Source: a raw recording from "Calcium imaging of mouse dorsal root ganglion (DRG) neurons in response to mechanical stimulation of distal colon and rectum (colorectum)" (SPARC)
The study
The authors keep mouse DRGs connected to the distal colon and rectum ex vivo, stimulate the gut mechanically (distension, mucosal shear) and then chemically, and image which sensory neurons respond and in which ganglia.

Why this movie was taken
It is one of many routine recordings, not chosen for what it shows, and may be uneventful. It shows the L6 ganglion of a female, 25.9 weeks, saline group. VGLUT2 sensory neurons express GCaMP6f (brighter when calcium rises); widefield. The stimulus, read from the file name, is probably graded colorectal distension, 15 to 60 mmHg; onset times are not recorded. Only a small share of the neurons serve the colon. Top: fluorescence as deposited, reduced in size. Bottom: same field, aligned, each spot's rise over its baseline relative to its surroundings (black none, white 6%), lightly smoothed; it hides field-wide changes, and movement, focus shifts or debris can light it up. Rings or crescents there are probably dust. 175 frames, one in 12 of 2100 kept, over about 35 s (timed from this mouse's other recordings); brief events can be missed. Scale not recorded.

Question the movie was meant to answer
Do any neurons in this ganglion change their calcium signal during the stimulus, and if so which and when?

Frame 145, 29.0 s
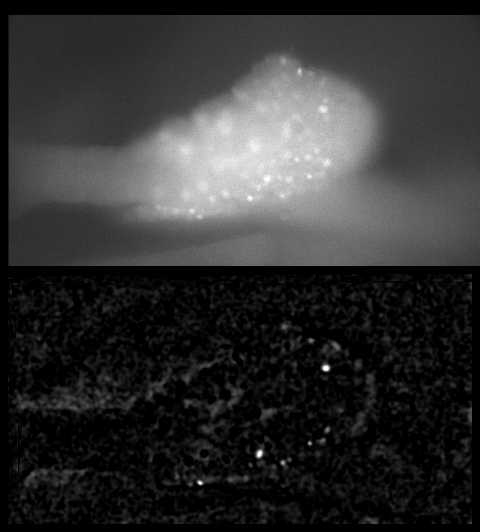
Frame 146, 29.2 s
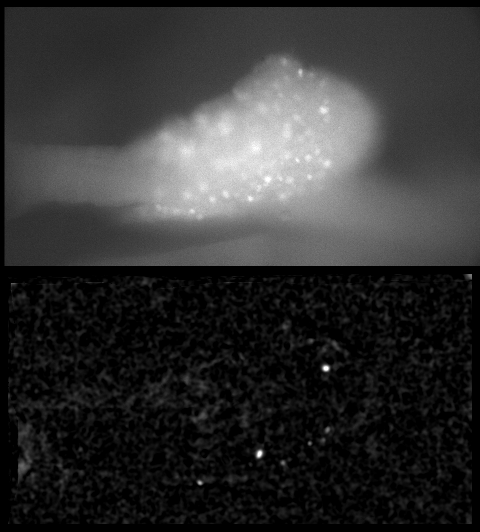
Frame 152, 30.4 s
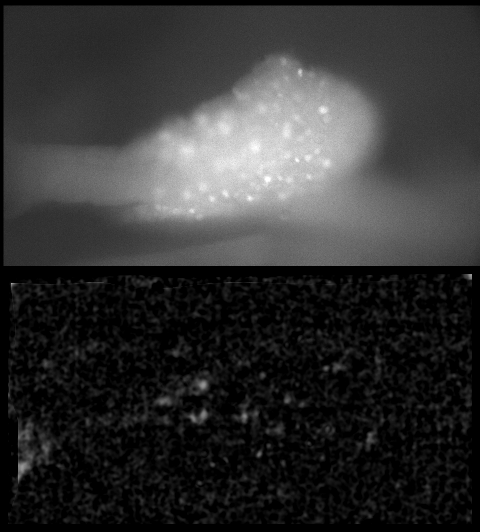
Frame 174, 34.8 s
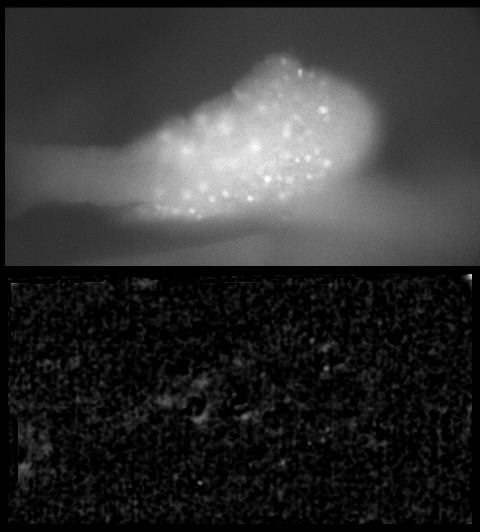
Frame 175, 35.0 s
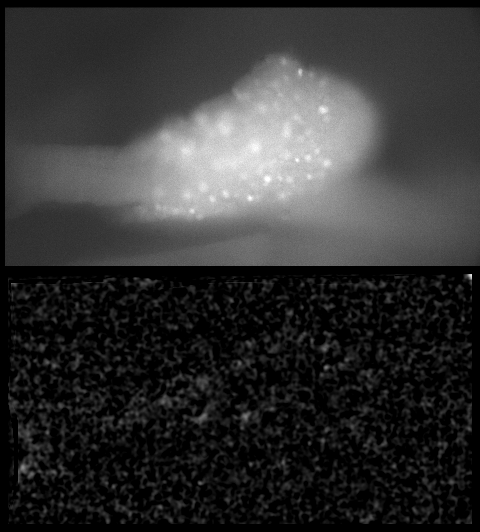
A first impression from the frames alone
Repeated brief calcium rises after the last pull, in one responder but not the other. Seen: after falling near baseline by 30.4 s, this cell shows three small rises at the same place, near 31.6, 33.2 and 34.4 s, while the tissue only creeps. The lower-margin neuron stays quiet. Inference: after-discharge following the strongest step, spontaneous bursting unmasked by the stimulus, or firing driven by residual gut contractions that the other afferent does not sense. Spacing of roughly 1.2 to 1.6 s hints at a rhythm, but three events cannot establish one. No such rises were noted at this place before the first pull, though displaced focus could have hidden them.

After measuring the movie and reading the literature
Gut sensory neuron flickers after stretching ends
One mouse nerve cell that responded to the presumed strongest stretch of the colon gave two clear and one weaker calcium rise in the six seconds after release, while none of the eight other responding spots in that recording did; the cause is untested, and weak earlier rises in the same cell mean it may simply fire now and then.

No test of cause was possible here: there is no pressure trace, muscle block or nerve cut, and the recording ends six seconds after release. What can be settled is whether the rises are real, and whether they are special to this moment.

Sensory neurons of the L6 ganglion carry stretch signals from the colon and rectum. In this movie a dim cell beside a bright soma responds strongly only to the last of four presumed distension steps. After returning to baseline it rises near 31.6, 33.2 and 34.2-34.4 s, by 2.4, 5.2 and 3.0%. Two events are firm and one is weaker: in 3 of 3 event maps the cell is the ganglion's strongest point, its variability ranks first among 33,204 pixels, and 0 of 3,000 random pixels show two such peaks. The lower neuron is quiet, as are all 8 other responding spots (1 of 9 with late peaks).

Movement did not make the signal. In 27 one-pixel tissue steps while the cell was quiet it changed 0.07 +/- 0.30%, and large jumps did little. The bright soma 8 pixels away is flat. Keeping one frame in 12 can hide spikes and distort spacing, but the unsmoothed trace shows the same multi-frame rises.

Several measurements weaken the after-discharge reading. The cell was not silent earlier: a bump at 20.9 s passes the same detector, and a doubtful one precedes the first pull. Two peaks in the last 23 frames against one in the 115 before is only a weak rise in rate. In other trials where the cell responded, a late peak occurs in Lyr3 but not Lyr1 (1 of 2), and in Lyr3 it already responded at the second step. A contraction reading is not established either. Two of three rises begin at small tissue steps, but chance gives that with p 0.17, and the spot that rises together, (144,311), simply follows displacement (r 0.76).

Inference: the events are probably a few action potentials, since the same laboratory reports single-spike transients above 3% lasting about 1.3 s. Ongoing low-rate firing (35%) and contraction-driven firing (33%) are about equally likely; true after-discharge follows (20%). A review says that muscular afferents respond to contraction as well as distension. No rhythm can be claimed from three events.

The nearest opened paper, PMC6513768, uses the same approach and classifies responses during steps; the passages read do not discuss the time after release. What is left as new is one cell's late flicker, of an expected kind.

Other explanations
1. After-discharge. For: 2 peaks in 23 frames after the last step versus 1 in 115 before; Lyr3 repeats with 1. Against: absent in Lyr1; Lyr3's cell also responded to steps 2 and 3; signal first returned to baseline; one strong step per recording. 0.20.
2. Ongoing or spontaneous firing. For: earlier bumps; many human bowel muscular afferents fire at rest (PMC5754853). Against: clustering. 0.35.
3. Residual contraction or creep. For: creep after release, 2 of 3 onsets at steps. Against: chance p 0.17, rise 3, lower responder silent. 0.33.
4. Movement, focus or alignment artefact. For: two onsets at one-pixel steps. Against: 27 quiet steps without effect, much larger shifts without effect, bright neighbour flat, maps centred on the cell. 0.05.
5. Noise, display or smoothing. Against: unsmoothed trace, 0 of 3,000 null pixels with two peaks. 0.02.
6. A 1.2-1.6 s rhythm: cannot be tested with three events, and event 2 may be two merged.

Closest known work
Nearest: PMC6513768 (opened): same preparation type and indicator, 5-s graded distension, single spikes resolved at >3%, LT/HT classes. Same: cell type, stimulus, transient size. Left as new: two firm and one weaker rise after release in one cell, not discussed in the passages read.
PMC7991386 (opened): 1.31 s single-spike transients; no post-release activity in the parts read.
PMC6288476 (review, passages opened): muscular afferents respond to contraction as well as distension.
PMC5739434 (passages opened): rat bladder afferents in L6 roots fire with transient bladder contractions; other organ and species.
PMC5754853 (passages opened): 17 of 21 human bowel muscular units spontaneously active; other species.
PMC3791392 (passages opened): stretch-evoked firing in mouse colorectal afferent endings with contractions blocked; does not address release in the passages read.

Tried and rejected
First measured the bright soma (110,323) by mistake: flat; a check relocated the active site 8 px above. It serves as a neighbouring control.
Neighbour traces contaminated by the alignment border were dropped for ganglion-masked nulls.
Rejected: the idea that tissue steps trigger the rises (2 of 3 onsets, chance p 0.17) and use of (144,311) as a second neuron firing in step (displacement r 0.76).
Raw-data handling: 1 frame in 12 kept and size reduced. Thinning cannot create multi-frame rises at one cell but can hide spikes and distort spacing. Lossy coding was not separately tested; random pixels pass through the same processing. Temporal smoothing is excluded by the unsmoothed trace. No repeated frames in 151-175; 19-22 pixels near saturation in the later frames checked.
Searches for colonic after-discharge found no direct match in the openly licensed index; this does not prove absence.
Not run: full-rate trace, longer recording, smooth-muscle block, nerve cut.

